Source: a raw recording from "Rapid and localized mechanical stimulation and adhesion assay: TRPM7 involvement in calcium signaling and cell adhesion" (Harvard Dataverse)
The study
The authors vibrate the soft gel beside single human umbilical vein endothelial cells (HUVECs) with a glass probe and image intracellular calcium, comparing gel coatings in one series and TRPM7 siRNA with non-targeting siRNA in another.

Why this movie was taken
It is one of many single-field recordings, from the coating series: fully treated gel (Sulfo-SANPAH plus fibronectin, the "High Fn" control), no siRNA, 20 kPa polyacrylamide, 37 C. Left: DIC. Right: same field, YPet/ECFP ratio of the Cameleon FRET sensor (higher = more calcium), log scale: blue <=1.5, cyan 2.0, green 2.7, yellow 3.7, red >=5. Brightness follows sensor fluorescence; colour in dim areas is unreliable. 40x widefield; pixel size not recorded (about 0.4 µm, inferred). 16 unevenly spaced frames at 0, 30, 60, 90, 120, 205, 210, 215, 225, 235, 245, 255, 265, 275, 305, 335 s. The stimulus falls between frames 5 and 6 (120-205 s), while imaging was paused: per the paper, the probe was set 6 µm from the cell edge, briefly vibrated (about 207 Hz) and lifted. The vibration is not filmed and probe position is not logged. Fluorescence was smoothed and background-subtracted; no bleach or drift correction.

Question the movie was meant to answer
Does the calcium ratio differ before and after the vibration, and if so where and for how long?

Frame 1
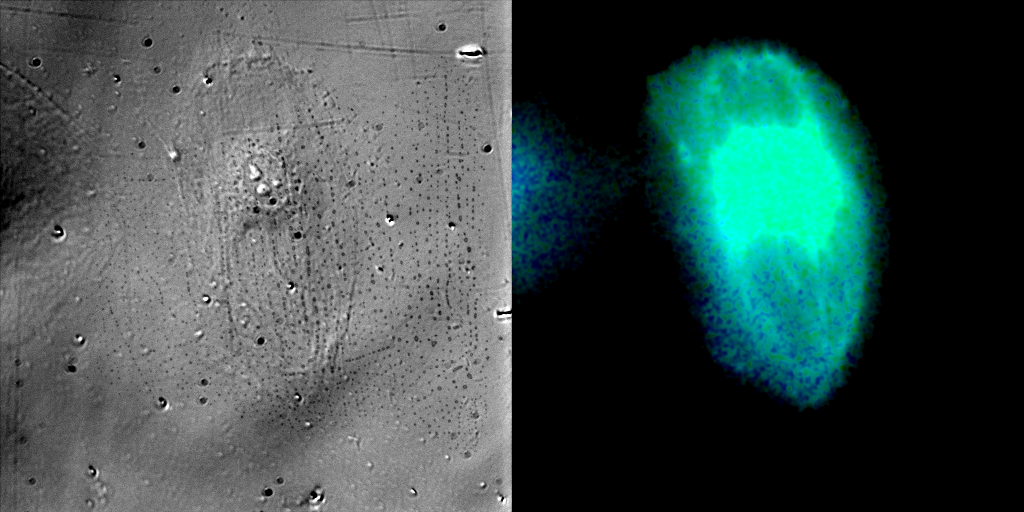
An endothelial cell lies spread and elongated on a 20 kPa gel, with a dimmer neighbour beside one end. It grips its fibronectin coat, presumably through integrins coupled to actin; the long streaks along the cell body in DIC are probably stress fibres, although rows of dark dots there are dirt in the light path. Endothelial cells normally hold cytosolic calcium near 100 nM by pumping it out across the plasma membrane and into the ER. In other HUVECs on vibrated gels, removing outside calcium abolished most responses, and emptying the ER or blocking phospholipase C left mainly local ones (PMC3203865), so entry starts the signal and ER release spreads it. TRPM7 is this study's candidate channel. Shaking the gel should deliver force largely through matrix attachments. Cameleon reports the result: calcium-bound calmodulin folds onto its partner peptide, bringing ECFP and YPet together and raising the ratio.

The cell now looks unstimulated, with a ratio slightly above 2 through the thick, granule-rich centre and no local hotspot or wave. This region is brightest probably because more sensor-filled cytoplasm lies in the light path, not because calcium is higher there. The thin cytoplasm at the end near the neighbour reads the same as the centre, while the opposite end reads about 5-10% lower, which could be calcium or uneven background. One frame cannot show whether this baseline is steady; the next four will test that.

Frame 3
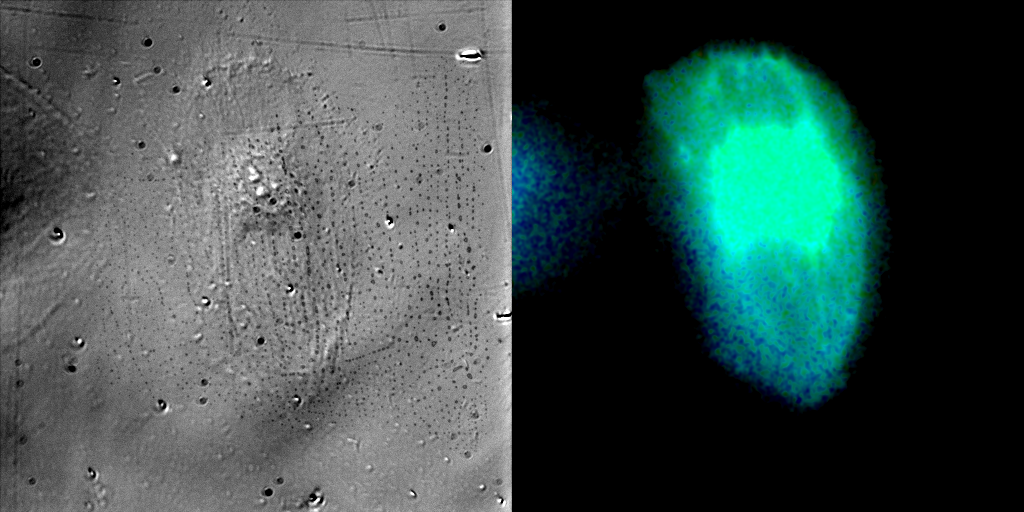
The cell is holding its resting calcium steady, with pumping and leak apparently balanced. Across the first three frames (this one was taken at 60 s on the recording schedule, not the labelled 45 s), the Cameleon ratio in the thick central region stays just above 2. No hotspot, edge-started rise or travelling wave appears. HUVECs can fire spontaneous calcium spikes lasting tens of seconds. None is caught here, although a spike much shorter than the 30 s sampling interval could be missed.

At most, the ratio creeps up very slightly, about equally in the centre and thinner cytoplasm. A channel opening at one site would more likely start locally, so slow baseline drift, unequal bleaching of ECFP and YPet, or the small focus change seen in DIC is probably enough to explain it. The outline and the presumed stress fibres keep their arrangement, so the cell shows no retraction. This supports a quiet baseline, with two pre-stimulus frames still to come.

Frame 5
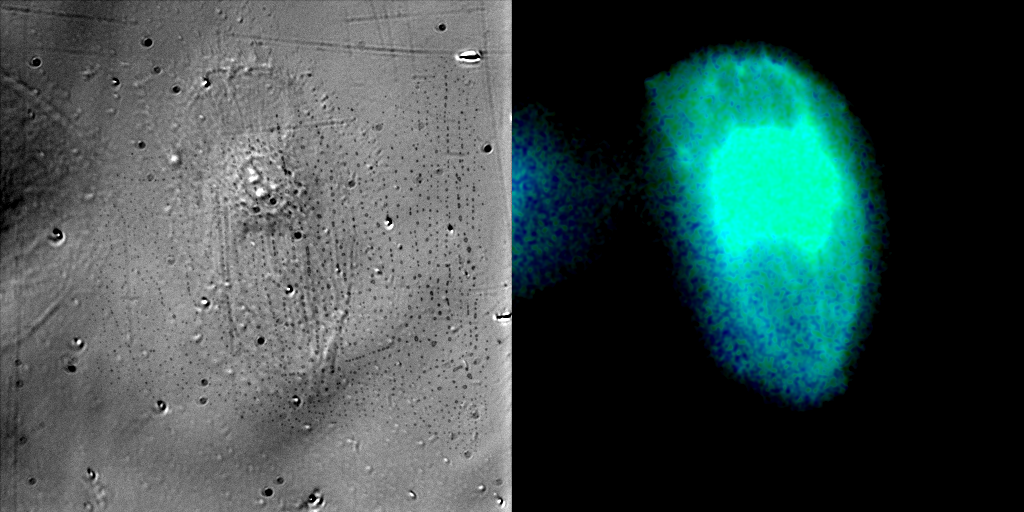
The cell reaches the end of its rest period with calcium still held near its resting level. This is the last frame before the vibration, taken at 120 s on the recording schedule. The Cameleon ratio in the thick central region remains just above 2 and, if anything, has slipped back slightly across the whole cell since 60 s. No local rise or wave accompanies it, and the small change is too uniform and too close to frame-to-frame variation to count as a calcium signal.

That reversal weakens my earlier suggestion of a steady upward drift; small fluctuations, including the focus shift that sharpens the central granules in DIC, are a likelier cause. The cell may not be mechanically still, though: its length has fallen by about 1% since the start, both ends drawing in by roughly 1 µm or less, and the tip far from the neighbour is beginning to square off. Slow actomyosin contraction or ordinary edge turnover could do this, and focus may contribute. Five samples over two minutes give a usable calcium baseline, though brief spikes between them remain possible. Imaging then pauses until 205 s, so a calcium rise that begins and ends within the gap would be missed.

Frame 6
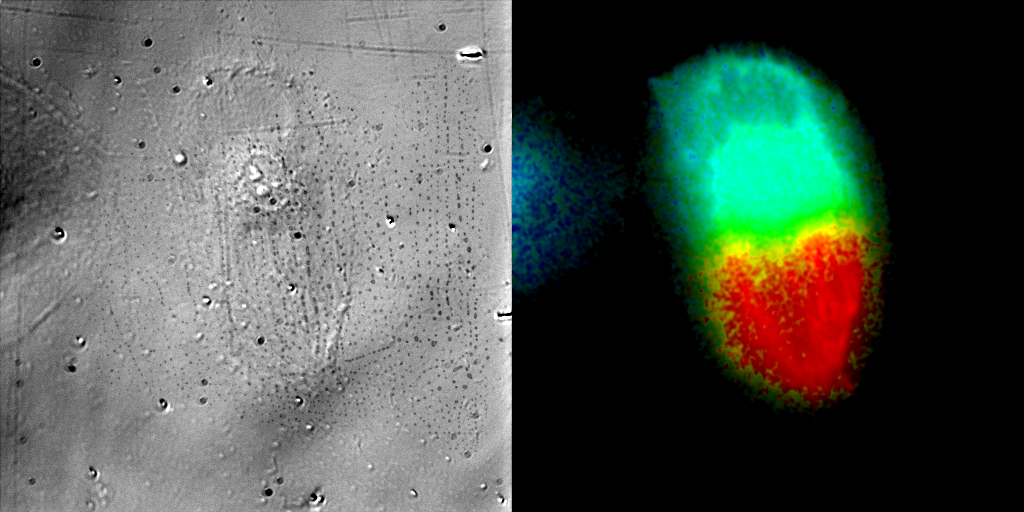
The cell has answered the stimulus with a large calcium rise confined to one half. In this first frame after the vibration, 205 s on the recording schedule, the Cameleon ratio has gone from about 2 to 5 or more throughout the thinner cytoplasm on one side of the thick central region. It falls steeply at that region's border, while the far half stays near baseline, as does the dim neighbouring cell. A focus shift or bleaching would not create such a boundary.

Calcium probably entered through force-activated channels near the probe, which I guess was beside the elevated end, and ER release through IP3 receptors may be extending it. Vibrated HUVECs elsewhere gave whole-cell rises in 80% of cases and local ones in 20% (PMC3203865). The sharp border could be a wave caught mid-passage, since mechanically started waves cross chains of HUVECs at about 17 µm/s (PMC3531288); a held gradient is also possible. A small membrane tear could look similar, although the cell is still spread and its presumed stress fibres are in place. Its tip has sharpened into a corner, a change that was beginning before the vibration. The next frame, 5 s later, should distinguish a moving front from a stationary one.

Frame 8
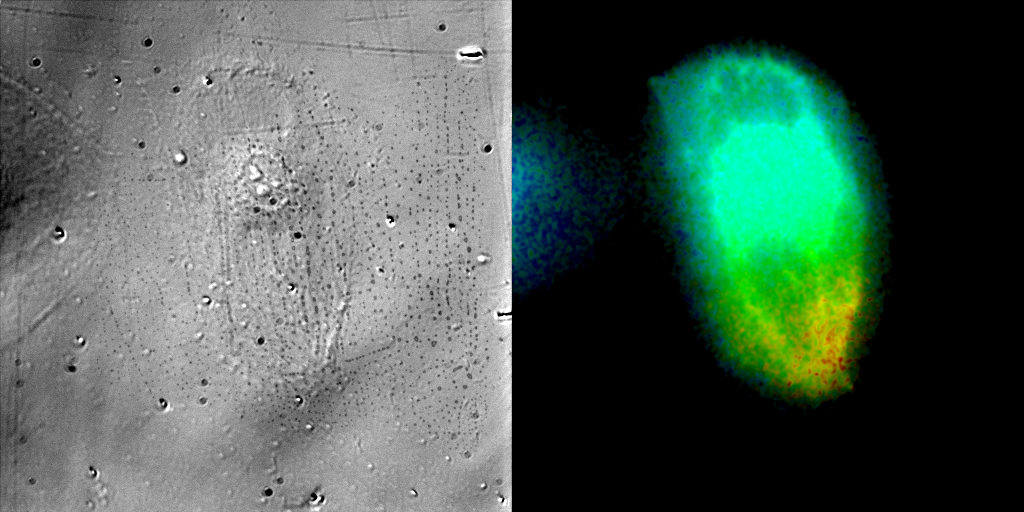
The cell is clearing its calcium quickly, and the strong signal has not reached the other half. At 210 s on the recording schedule, the raised ratio spreads into the thick central region, furthest along one flank, while the side behind it begins to fall. The spread weakens with distance: just over 3 at the near edge of the centre, about 2.5 in its middle and barely above rest beyond. By 215 s, the centre is back near 2.2 and the stimulated half has dropped from 5 or more to roughly 3-4.

This weakens my idea of a wave caught mid-passage. The front moves roughly 2-3 µm/s, assuming 0.4 µm pixels, and fades as it goes, which looks more like calcium diffusing down its gradient and being removed than a self-renewing wave. Entry or release has probably fallen sharply, letting SERCA and plasma-membrane pumps, perhaps with mitochondria, win. The ratio stays highest at the outer edge and tip on one side, possibly near the original source or a slower-clearing region. The rapid recovery argues against a lasting membrane tear, though one that resealed remains possible. The edge of the responding end has drawn in by about 1 µm since 120 s, while the presumed stress fibres keep their arrangement.

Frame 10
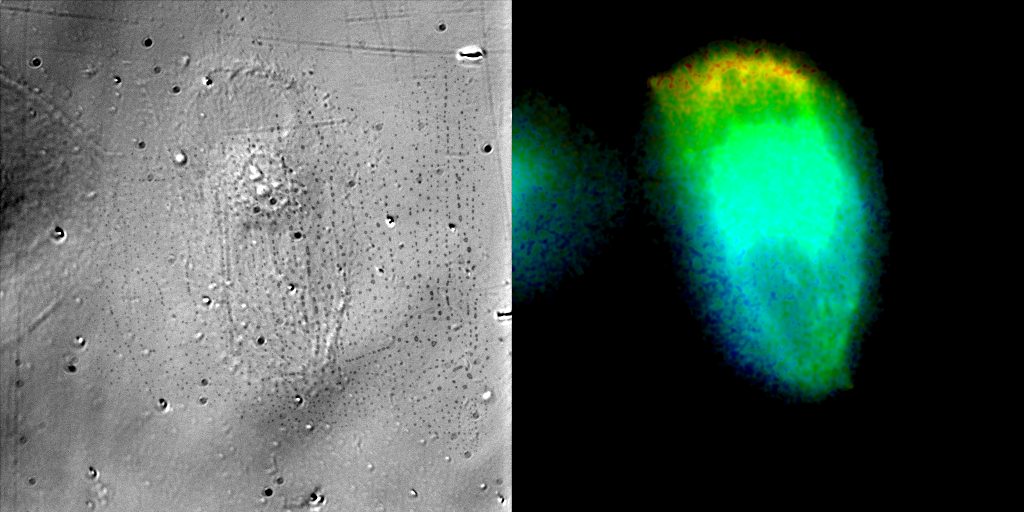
The cell now raises calcium at its opposite end while the first responding half recovers. By 225 s on the recording schedule, the first half is back near 2 except along one flank, and a new rise to about 3.5 has begun in the thin cytoplasm facing the neighbouring cell. By 235 s it has swept along that end's margin, where the ratio reaches about 3.5-4, and edges into the thick centre, which stays below 2.5.

This late, spreading rise suggests regenerative release from IP3-sensitive ER rather than leftover calcium diffusing across, since the centre stayed near 2 in between; a route missed between frames remains possible. The neighbour also jumps from about 1.9 to 3.3 at 225 s across all of its visible part and is nearly back by 235 s. ATP or gap-junction signalling could link the cells, but 10 s sampling cannot show which led, or exclude spontaneous spikes. A sister cell in the same dish raised its opposite end the same 20 s after imaging resumed, with its neighbour quiet, so a neighbour's rise is probably not required.

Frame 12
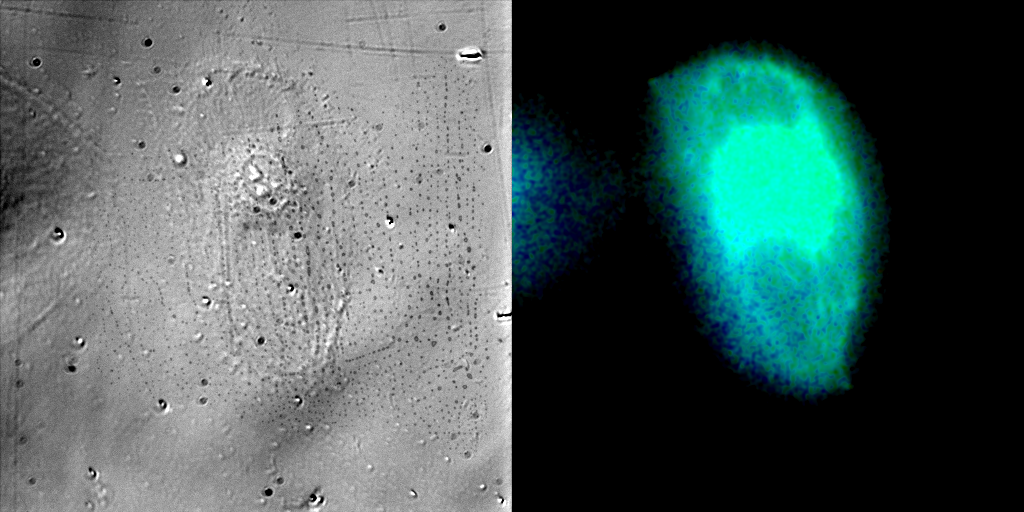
The cell is ending its second calcium rise: clearance outpaces supply, and the end facing the neighbour returns almost to rest within 20 s. The Cameleon ratio there falls from about 3.5-4 at 235 s on the recording schedule to roughly 2.3-2.6 at 245 s and just above 2 at 255 s, with the outer margin slowest. This resembles the first half's recovery, so the same SERCA and plasma-membrane pumps probably clear both ends. The residual rise at the first end's flank also fades, and the neighbour stays low.

The second rise dies out without visibly crossing the centre, so my case for regenerative ER release is weaker; brief local release or channel entry fits too. The centre's small response is probably not just a failure to report, because the near edge of this same bright region climbed above 3 during the first rise. Its greater volume, buffering or uptake could be absorbing the calcium. No third rise appears. The tip of the first responding end has kept drawing in, by about 3 µm since 120 s, which could be contraction or loosened adhesion.

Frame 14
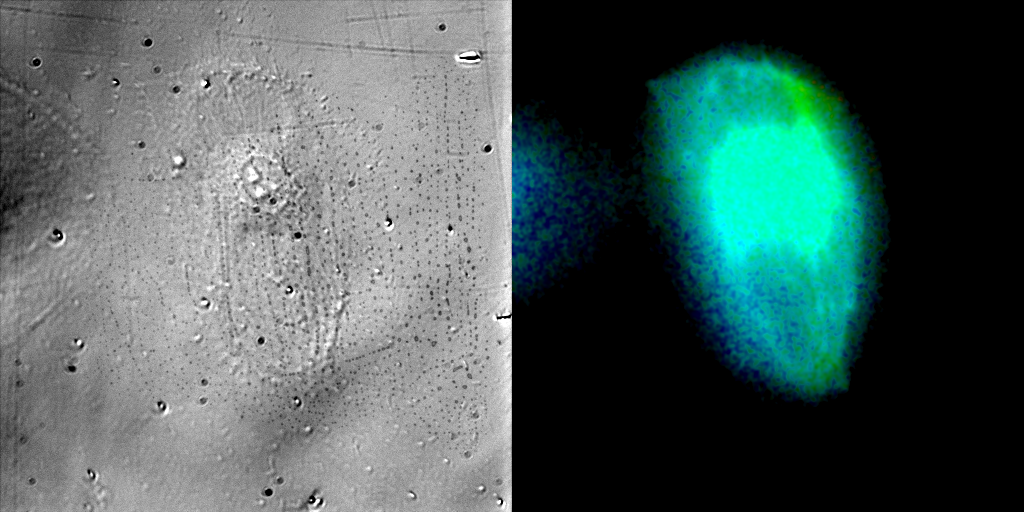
The cell starts a third calcium rise, smaller and more local than the first two. At 265 s on the recording schedule it is essentially at rest; by 275 s the Cameleon ratio has climbed to about 2.6-2.8 in a patch of the outer margin at the end that produced the second rise, on the shoulder away from the neighbour. The centre and most of the cell stay near 2. The far tip also reads slightly high, about 2.2 against 1.95-2.0 at rest, though it is dim.

A fresh local source has probably opened: IP3 receptors releasing again after refilling and recovery, or channel entry through the margin. The neighbour stays low, so it shows no sign of triggering this rise, which modestly favours a source within the cell. Coming about 40 s after the second peak, the rise suggests repeated activity, whether prompted by the vibration or spontaneous. One frame cannot say whether it will spread. The first responding end continues its slow retreat and now lies about 3 µm inside its position at 120 s.

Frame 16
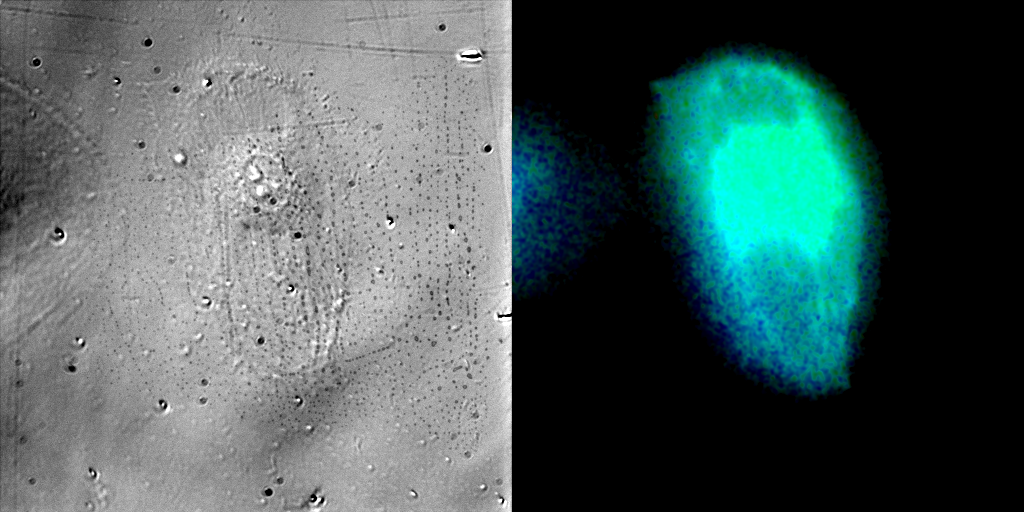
The cell has cleared its third calcium rise and is back at rest. The patch at the outer margin, about 2.6-2.8 at 275 s on the recording schedule, reads its starting value of about 2.2 at 305 s and stays there at 335 s. The rise had gone within 30 s, which suggests brief local release or entry, though any spread between those frames would be missed. The far tip's faint rise faded over the same interval, so it may have been real. The neighbour stays low.

The movie's answer is yes: after a quiet baseline, Cameleon reports about 5 or more in one half, then a later rise at the opposite end and a small local one, all over by 305 s. Recovery to the starting ratio fits working pumps and a resealed or intact membrane. The cell has not kept its shape, however: it ends about 6% shorter than at the start. Its first responding end retreated some 4 µm after 120 s, two to three times faster than before, while the other end moved no faster; calcium-driven contraction is possible. The timing favours the vibration as trigger for the first rise. The later two could be aftershocks or spontaneous spikes, and 30 s sampling could hide more. One cell cannot identify TRPM7 as the channel.

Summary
An endothelial cell keeps cytosolic calcium low by pumping it out and into the ER; force on membrane or adhesions can open calcium channels, and ER release can add to the entry. Over five samples from 0 to 120 s on the recording schedule, this cell held its Cameleon ratio near 2. At 205 s, the first frame after the vibration, one half read 5 or more while the far half stayed near rest. The rise spread weakly into the thick centre at 210 s, fell to 3-4 by 215 s and was mostly gone by 225 s, so removal had overtaken supply. A second rise then began at the opposite end, facing the neighbour, reached about 3.5-4 at 235 s and was nearly cleared by 255 s. A small third patch, about 2.6-2.8, appeared at that end's margin at 275 s and had gone by 305 s. Pumps probably did the clearing; channel entry, ER release or both could have supplied the calcium. In earlier work on vibrated HUVECs, entry started the response and ER release spread it (PMC3203865).

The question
The movie clearly shows a before-after difference but only partly answers its duration and cause. The baseline frames (0-120 s) are quiet, and the 205 s frame shows at least a 2.5-fold higher ratio in one half. That half was mostly recovered by 225 s, with a flank lingering until about 255 s. Later rises at the other end (225-255 s, and around 275 s) extend activity to roughly 70 s after imaging resumed, and 305 and 335 s are near rest. The onset lies in the unfilmed gap, so peak and full duration are unknown. Without a logged probe position or an unstimulated control, vibration is the likely trigger of the first rise, not a proven one: one sister cell in this dish spiked once before its vibration, so spontaneous spikes do occur.

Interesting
The second rise came with a jump in the dim neighbour at 225 s, at the end facing it. ATP or gap-junction signalling might link the cells, in either direction. A sister cell also raised one end, then the opposite end 20 s after imaging resumed, while its neighbour stayed quiet; a delayed response within the stimulated cell is therefore plausible. Confidence in the second rise is high, but in the link low. Faster imaging with apyrase or a gap-junction blocker would test it.

The thick centre damped both rises, responding mainly along its edges. Saturation is unlikely to explain all of this, since part of the same bright region climbed above 3 at 210 s. Greater volume, perinuclear ER or mitochondria could buffer calcium there. Confidence is moderate; confocal imaging and a nuclear-targeted sensor would test it.

The cell shortened by about 6%, roughly 8 µm if pixels are 0.4 µm. Shortening had begun before the vibration, but afterwards the first responding end retreated two to three times faster and its rounded tip became a sharp corner. This fits local contraction driven by calcium, or loosened adhesion. Focus changed too, so confidence is moderate in the retreat and low in its cause. Membrane labelling, traction microscopy and myosin inhibition, with unstimulated controls, would test it.

